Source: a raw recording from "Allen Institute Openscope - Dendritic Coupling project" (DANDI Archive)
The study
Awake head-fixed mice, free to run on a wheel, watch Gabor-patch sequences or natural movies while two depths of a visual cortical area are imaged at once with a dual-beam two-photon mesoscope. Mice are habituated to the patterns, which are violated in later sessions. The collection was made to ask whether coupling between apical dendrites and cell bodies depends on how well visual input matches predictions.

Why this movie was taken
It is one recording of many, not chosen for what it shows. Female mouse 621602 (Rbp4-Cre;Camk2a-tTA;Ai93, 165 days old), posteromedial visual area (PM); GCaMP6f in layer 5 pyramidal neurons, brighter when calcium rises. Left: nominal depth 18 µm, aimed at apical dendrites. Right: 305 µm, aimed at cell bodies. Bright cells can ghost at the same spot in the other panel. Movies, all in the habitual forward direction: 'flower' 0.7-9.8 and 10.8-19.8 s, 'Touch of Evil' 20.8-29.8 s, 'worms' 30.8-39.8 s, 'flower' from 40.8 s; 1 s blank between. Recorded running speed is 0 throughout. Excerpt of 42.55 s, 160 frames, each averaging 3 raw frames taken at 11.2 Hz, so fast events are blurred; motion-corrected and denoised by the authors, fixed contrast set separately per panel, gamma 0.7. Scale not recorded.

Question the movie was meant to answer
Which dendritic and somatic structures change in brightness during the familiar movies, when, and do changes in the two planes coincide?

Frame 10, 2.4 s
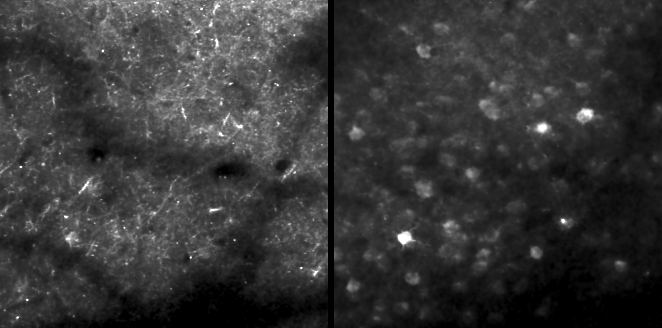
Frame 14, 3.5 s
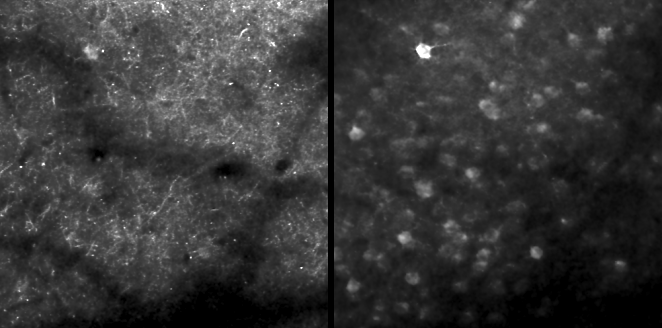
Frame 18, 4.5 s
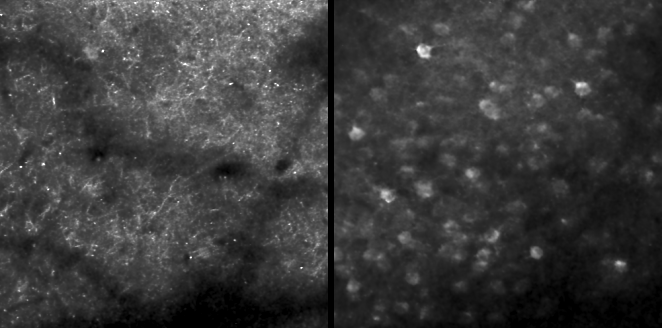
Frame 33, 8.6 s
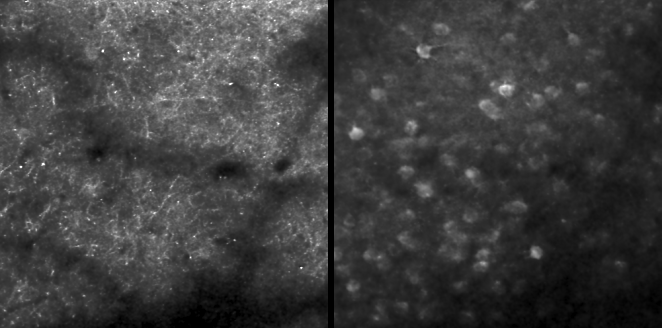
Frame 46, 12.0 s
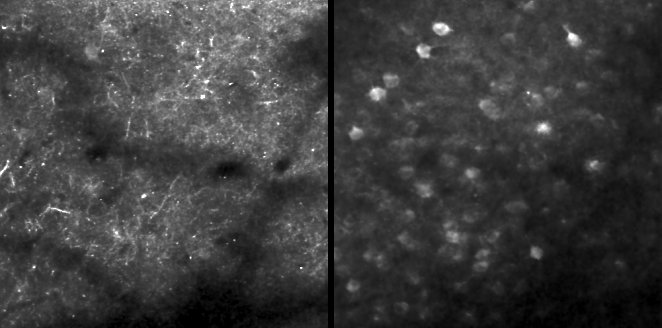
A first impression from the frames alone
One tuft segment joins two multi-branch events that include its putative trunk, then flares alone at 19.3 s. Frames: at 2.1-2.4 s and 33.5-34.0 s this segment lights together with other tuft segments and a tiny deep spot, as one neuron's trunk and tuft would. At 19.3 s the same segment is clearly bright, but those other segments and the deep spot stay dark. Known: in V1, most layer 5 tuft events are shared with the same cell's soma, and purely local tuft events are reported as rare. Inference: this could be a branch-limited event, in a branch whose trunk can be monitored in the same recording. The alternative is a different process crossing at the same place.

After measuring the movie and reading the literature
Two overlapping dendrites mistaken for one
A bit of dendrite that seemed to flash on its own most likely is two dendrites lying almost on top of each other, and its 'solo' flash came from the second one, together with a different deep spot and, faintly, other branches.

A short tuft segment seemed to join two multi-branch events and then to flash alone at 19.3 s. The three flares are real (15.3, 6.8 and 12.4 MAD), and at 19.3 s the named partners and first deep spot are indeed flat. The segment, though, is probably not one structure, and the flash is not alone. The deciding tests, a z-stack and raw traces, could not be run; the link from deep spot to tuft rests on timing.

The outline changes. At 19 s the left end brightens by 52-67 units, yet by at most 22 and 6 in the two joint events, which are brighter overall. The right upturn does the reverse: 48-62 in the joint events, 6-7 at 19 s. Image shift is at most 0.12 px. Clipped pixels exist in the joint events, but removing them leaves the same gap: 0.88 between joint events, 0.66 and 0.60 against the 19 s event. A single process that fires more weakly should keep its outline.

The second process has its own deep partner. A spot near (270,235) flares at 19 s and in 0 of 2 joint events. Deep flares are common (72% of frames have a new one), so one coincidence proves little. In the recording from the day before, the same outline (r 0.90) flares twice, both times with that spot: 3 of 3 events in all. Circular shifts never match the correlation in either movie (0 of 145 each), and the upturn follows the first spot instead. One mouse and one site were examined; the other movie of this mouse is silent here.

The earlier day's events show sibling segments. A mask of these, applied to the main clip, rises most at frame 72 and exceeds all displaced masks (98.4 against 35.4). Two siblings are imperfect. The one at (163,200) is silent in one earlier event and peaks early in the other, so it is probably another cell. The one at (292,167) also rises in the first joint event. The remaining two are clean. The left end also shows some correlation with the first deep spot (r 0.38; 3 of 145 shifts as high), as overlap would give.

So the flare is best read as a weak event of a second neuron whose dendrite overlies the first. Averaging and denoising could blur this, but would not recreate the same second outline a day earlier.

PMC6974354 reports branch-specific transients below 3% and warns of contamination from other cells' dendrites; PMC10192216 notes that segments often intersect. No paper on this dataset was found. Nothing is new beyond one worked example.

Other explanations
1. Branch-limited event in neuron 1 (first reader). For: partners and first deep spot silent. Against: left end dim in 2 of 2 stronger joint events; a different deep spot and other segments light; 3 of 3 events with that spot. About 3%.
2. Two branches of the same neuron, one independently active. For: morphology cannot be excluded. Against: the second process is dim in 2 of 2 joint events and has its own deep partner in 3 of 3. About 3%.
3. Motion, focus, clipping, denoising or 3-frame averaging changing the apparent outline. Averaging blurs time, not outline; shifts at most 0.12 px; clipping excluded; the outline recurs on another day. Denoising cannot be undone here. About 1%.
4. Ghost from the deep plane. Against: second deep spot lies about 60 px from the streak, and a ghost falls at the same position. Below 1%.
5. Neuron 2's 19.3 s event is branch-weighted: relative to frames 9-10 the day before, the streak reached 34%, siblings 10-16%, deep spot 31% (computed). Alternative: threshold, depth (2 um) and day differences. Open, weak.

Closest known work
Nearest: PMC6974354 (opened, passages). Sparsely labelled V1 layer 5 neurons; branch-specific transients under 3% of all, mostly the smallest; warns that contamination from axons or dendrites of other labelled neurons can be mistaken for local dendritic activity, and excluded overlaps. Same: the pitfall seen here. Different: V1, sparse and reconstructed; here PM and not reconstructed. New here: only one worked example, so nothing of general novelty.
PMC10192216 (opened, passages): apical segments 'often intersect with one another'. Different experiment.
PMC10860604 (opened, passages): somata and dendrites not recorded in the same neurons; no overlap case in the passages.
PMC8815790 (not opened, abstract only): neighbouring sources give false transients; unmixing method.

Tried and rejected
Motion: at most 0.12 px, rejected. Sliding footprints: 19 s against first joint event rises to 0.85, but needs a 1.5 px slide that registration does not show. Clipping: removed, the gap stays. Whole-clip correlation of the tuft plane with the second deep spot was too noisy to map siblings; replaced by the other-day mask. Null-frame z maps hold many blobs too, so same-frame blobs were not counted as evidence. Deep blobs correlated with the left end in the whole 3527 clip include three others besides the second deep spot (r 0.66-0.76 against 0.82), because that movie has much activity in its first seconds. Event of 3527 at frames 116-117: small rises at streak (20) and first deep spot (14), footprint ambiguous (0.71-0.78 with all), not counted. 'Right extension' pixels did not separate events. In the streak mask, 3 of 139 other windows exceed the frame-72 rise, as expected from the joint events.

